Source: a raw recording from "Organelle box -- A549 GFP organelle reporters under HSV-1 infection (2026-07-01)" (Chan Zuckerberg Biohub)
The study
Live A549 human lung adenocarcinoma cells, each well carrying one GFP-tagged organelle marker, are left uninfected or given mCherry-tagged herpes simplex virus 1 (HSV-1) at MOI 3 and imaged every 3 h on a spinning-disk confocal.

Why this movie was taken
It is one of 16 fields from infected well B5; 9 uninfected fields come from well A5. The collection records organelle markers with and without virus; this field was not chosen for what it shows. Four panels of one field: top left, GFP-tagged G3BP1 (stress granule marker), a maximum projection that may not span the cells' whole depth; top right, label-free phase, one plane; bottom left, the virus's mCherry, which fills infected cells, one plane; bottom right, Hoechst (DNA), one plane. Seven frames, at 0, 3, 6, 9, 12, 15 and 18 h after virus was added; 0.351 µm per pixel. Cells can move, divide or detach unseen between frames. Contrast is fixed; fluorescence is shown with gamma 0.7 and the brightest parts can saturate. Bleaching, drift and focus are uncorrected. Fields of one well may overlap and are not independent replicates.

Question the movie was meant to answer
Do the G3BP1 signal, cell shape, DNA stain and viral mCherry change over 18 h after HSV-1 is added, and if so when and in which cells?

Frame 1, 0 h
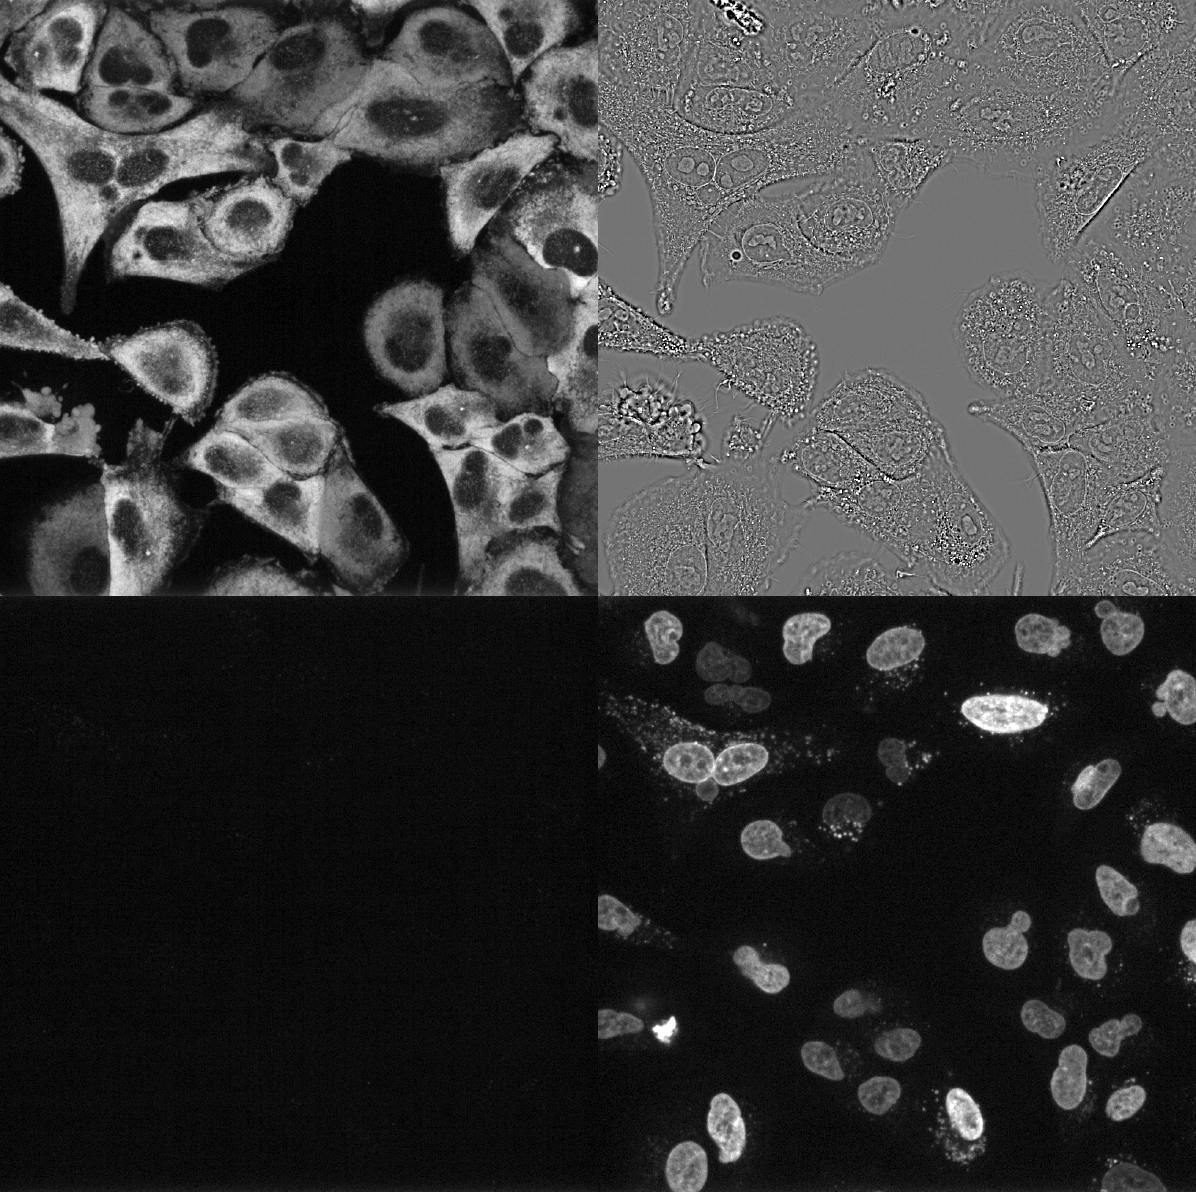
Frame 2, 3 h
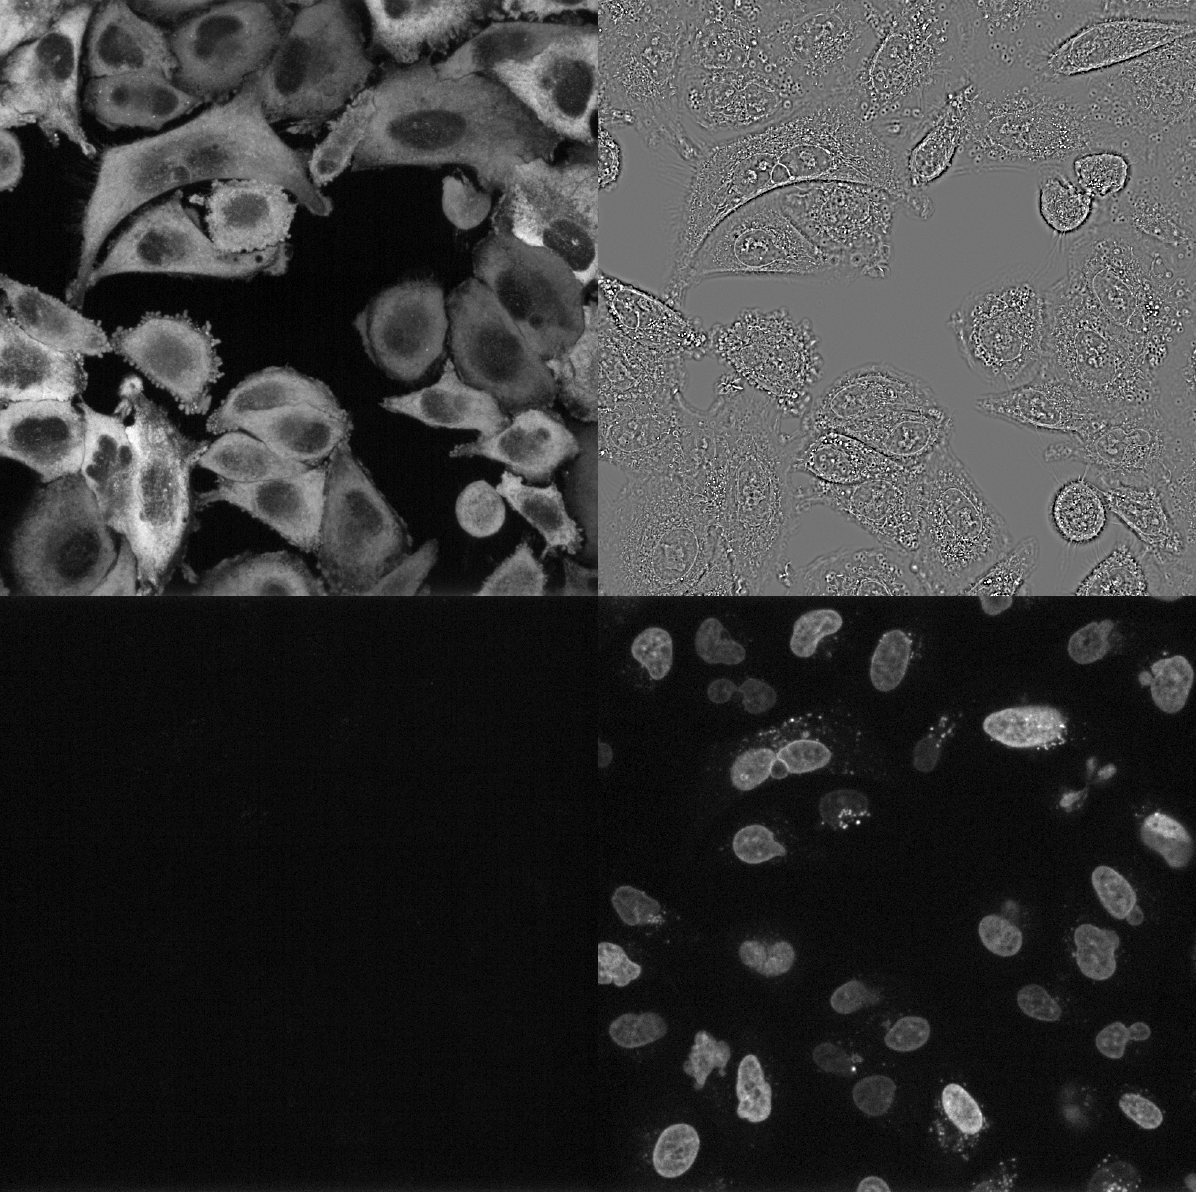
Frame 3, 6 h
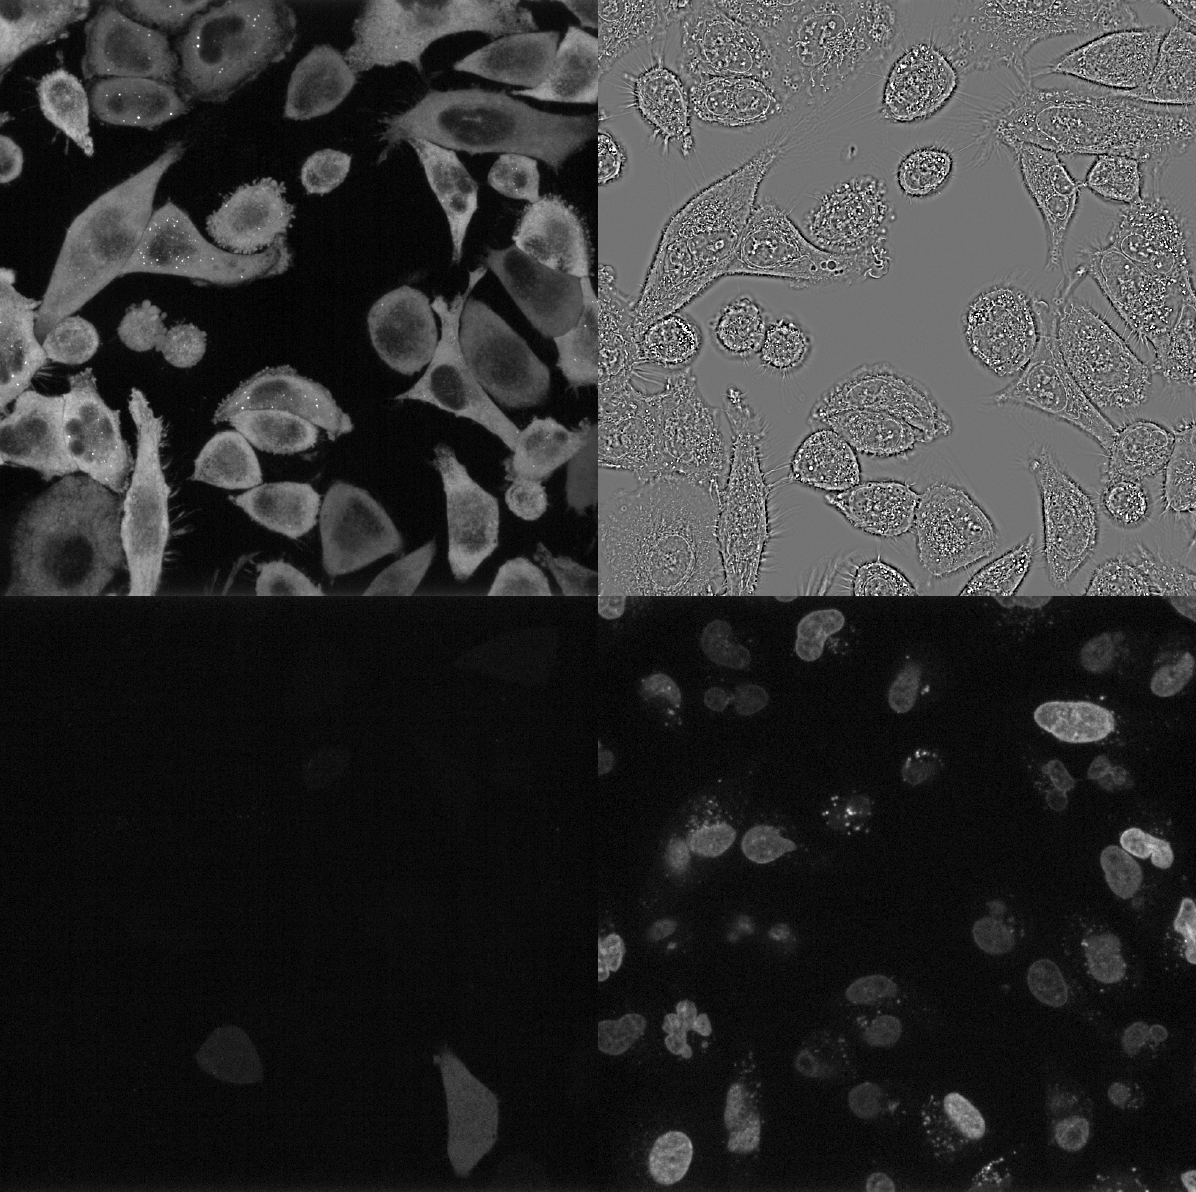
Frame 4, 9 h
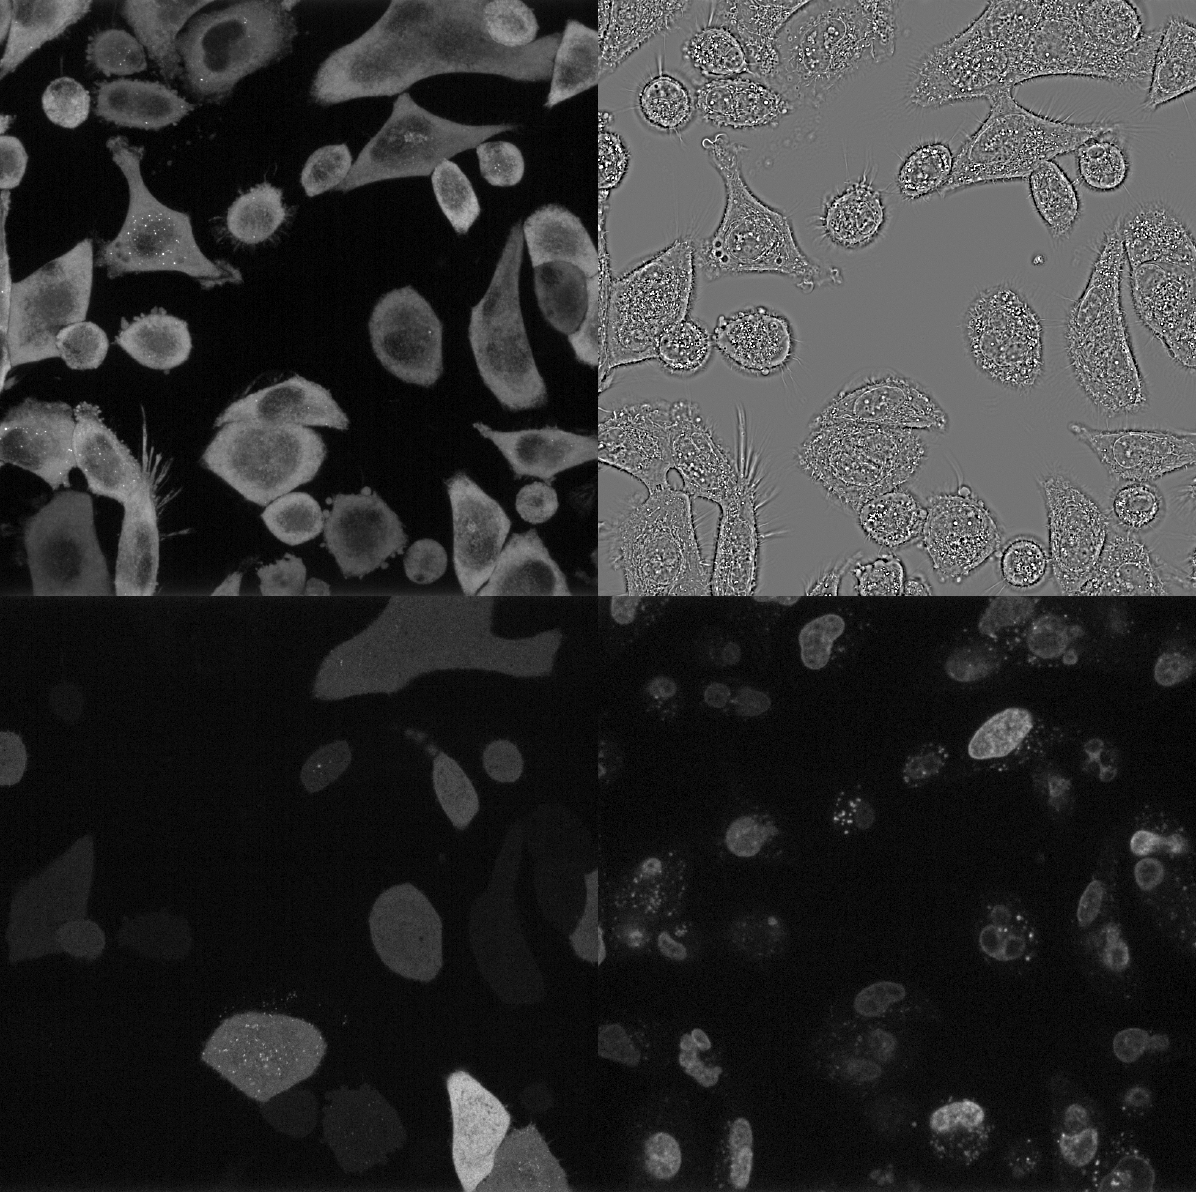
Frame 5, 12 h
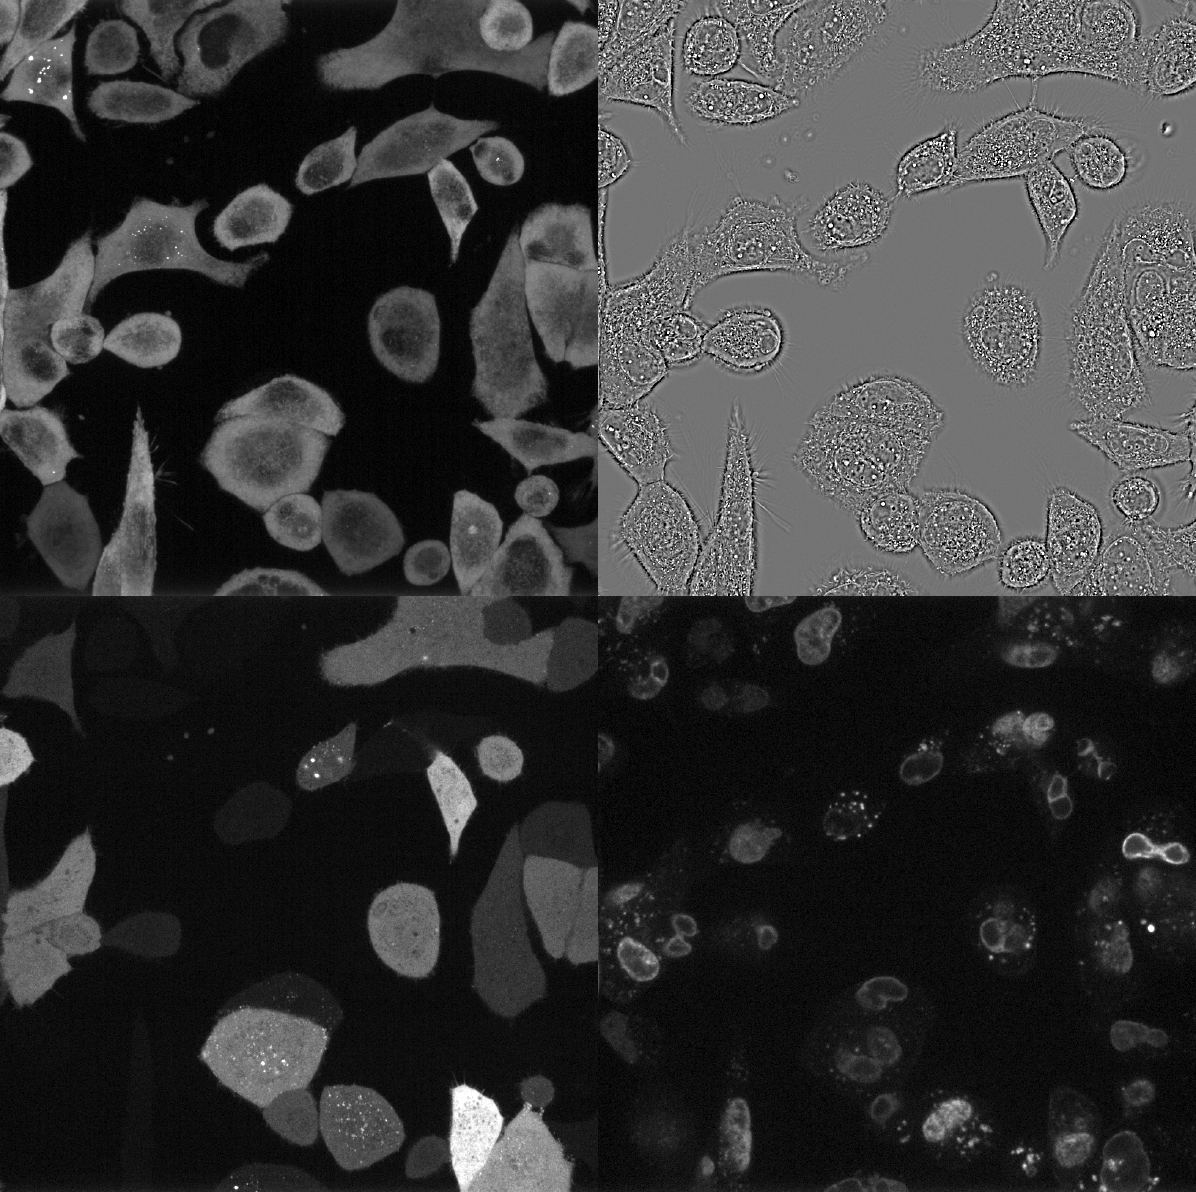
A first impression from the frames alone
G3BP1 loses its exclusion from the nuclear region before viral mCherry is visible. Frames and the measurements in the notes: signal over nuclei rises from about 0.3 to 0.5 of nearby cytoplasm by 3 h and about 0.8 by 15-18 h, while uninfected cells stay at 0.25-0.34. In the triangular cell, signal over the nucleus rises while nearby cytoplasm falls, which is harder to explain by a uniform loss of signal. Known from other work: G3BP1 has been reported in nuclei of HSV-1-infected Vero cells. Inference: G3BP1, or a fragment carrying the GFP, may enter nuclei early in infection. The main alternative is that contracting, thicker cells project more cytoplasm over the nucleus.

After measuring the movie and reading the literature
Stress-granule protein's dark nuclei fade in herpes-infected cells
Within 3 to 6 hours of adding herpes virus, before most cells show the viral colour, the dark hole that the nucleus makes in the G3BP1 picture fills in for about a third and then two thirds of measured cells; flattened image stacks cannot tell whether the protein entered the nucleus or whether shrinking, thicker cells put more cytoplasm over it.

G3BP1 is normally cytoplasmic, so each nucleus appears as a dark hole in the GFP panel. In infected fields these holes fill in. Against a cut-off exceeded by 5% of 436 control nuclei, 1 of 48 infected-well nuclei is above it at 0 h, 19 of 54 at 3 h, 38 of 53 at 6 h and 39 of 46 at 9 h. The main movie's median ratio rises from 0.28 to 0.65 by 6 h and 0.69-0.77 late; two other infected fields behave alike and three uninfected fields do not. None of the 54 cells at 3 h is above the mCherry cut-off, and at 6 h 29 of 44 cells without mCherry are already above the GFP cut-off. The observation is confirmed for these three fields of one well, though at 3 h it concerns a minority of cells.

Where the protein is remains untested, because the GFP panel is a maximum projection. The projection alone could have produced this: infected cells contract at the same time, and a thicker cell puts cytoplasm above and below its nucleus. Smaller footprint, fuller cell edges and stronger phase edges all go with higher ratios. Signal over infected nuclei rises gradually from centre to rim. One large cell loses its hole at 12-15 h and shows it again at 18 h after spreading. The flat upper-left cell keeps a dark nucleus with strong mCherry, and 21 of 79 late mCherry-positive nuclei stay below the control cut-off. Productive infection does not by itself abolish exclusion.

Other measurements speak against geometry alone. At a footprint of 500-700 um2, 11 of 12 infected nuclei at 6 h exceed the 95th percentile of 108 matched controls, and a regression with three geometric proxies plus nuclear area still leaves 1.7- to 1.9-fold. Nuclear signal also rises in absolute terms. These proxies are not height and few controls are as thick, so I put projection alone and a real nuclear share nearly level, about 45% and 40%.

The nearest opened paper, PMC11998503, reports nuclear G3BP1 in HSV-1-infected Vero E6 cells at 12 h. If entry is real, only earlier timing in living cells, and possible return, would be new. Cause and mechanism were not tested, and with one well per condition a well effect is not excluded. The record says full GFP stacks exist; mid-nuclear sections of these same cells would decide it.

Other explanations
B. Real nuclear entry of G3BP1-GFP as a substantial share, with thickening adding to it (about 40%). FOR: the excess left after three geometric proxies; absolute nuclear rise while cytoplasm falls; nuclear G3BP1 published in HSV-1-infected Vero E6 cells. AGAINST: no optical section; graded profile; exclusion returns in one cell and persists in 14-21 of 79 late mCherry-positive nuclei. Routes such as an immediate-early protein or loss of cytoplasmic mRNA are untested.
C. GFP-carrying fragment or leaky envelope (about 5%). FOR: diffuse filling. AGAINST: sharply dark nuclei in some late mCherry-positive cells. No blot or free-GFP control.
D. Loss of cytoplasmic GFP alone (under 5%). Summed GFP halves (68.8 to 32.4) and inflates the ratio, but does not give the absolute nuclear rise.
E. Focus, bleaching, display or segmentation as sole cause (under 5%). The same measure on controls drifts down. Hoechst is one plane and GFP a projection, so late outlines are less reliable.
F. Medium or well effect instead of virus: not excluded, one well per condition.

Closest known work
Nearest, PMC11998503 (opened at passages): PRV IE180 brings G3BP1/2 into the nucleus; in HSV-1-infected Vero E6 cells (MOI 1, 12 h, antibody stain) G3BP1 colocalises with ICP0 and ICP4 in the nucleus. Same: HSV-1 and more G3BP1 signal at the nucleus. Differs: here live A549, tagged G3BP1, 3-6 h onset, projections without proof of nuclear location. Left as new: only the early timing in living cells and the apparent return of exclusion in one cell. The dark late nuclei of some cells do not match accumulation in replication compartments, which that paper suggested for late PRV infection.
PMC6203436 (opened by keyword): mRNA decay by a gammaherpesvirus nuclease moves many RNA-binding proteins to the nucleus (abstract). No G3BP match; its references cite partial nuclear relocalisation of PABP1 in HSV-1 infection.
PMC9327678 (abstract only): HSV-1 vhs and nuclear PABPC1; a different protein.
PMC4810271 (opened at passages): HSV-2 vhs disrupts stress granules; TIA-1 in nuclear structures late; no nuclear G3BP in the passages read.
PMC13431489 (opened at passages): G3BP1 in STING signalling and HSV-1; nuclear G3BP1 not reported in the passages read.

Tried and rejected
Bleaching, saturation and gamma as sole cause. Cytoplasmic loss alone. Dependence on mCherry level: none at 3 h (rho 0.07, p 0.50), weak at 6-9 h (0.25-0.28). Footprint matching, regression and two thickness proxies reduced but did not remove the effect. Radial profiles first confounded by nuclear size, then restricted to nuclei deep enough for every bin. Discarded hand boxes that missed the cell: triangular cell at 18 h (4.48) and bright-Hoechst cell at 9 h (8.18). Not possible here: optical sections, true cell height, rounded uninfected cells at the same height, fractionation or blots.

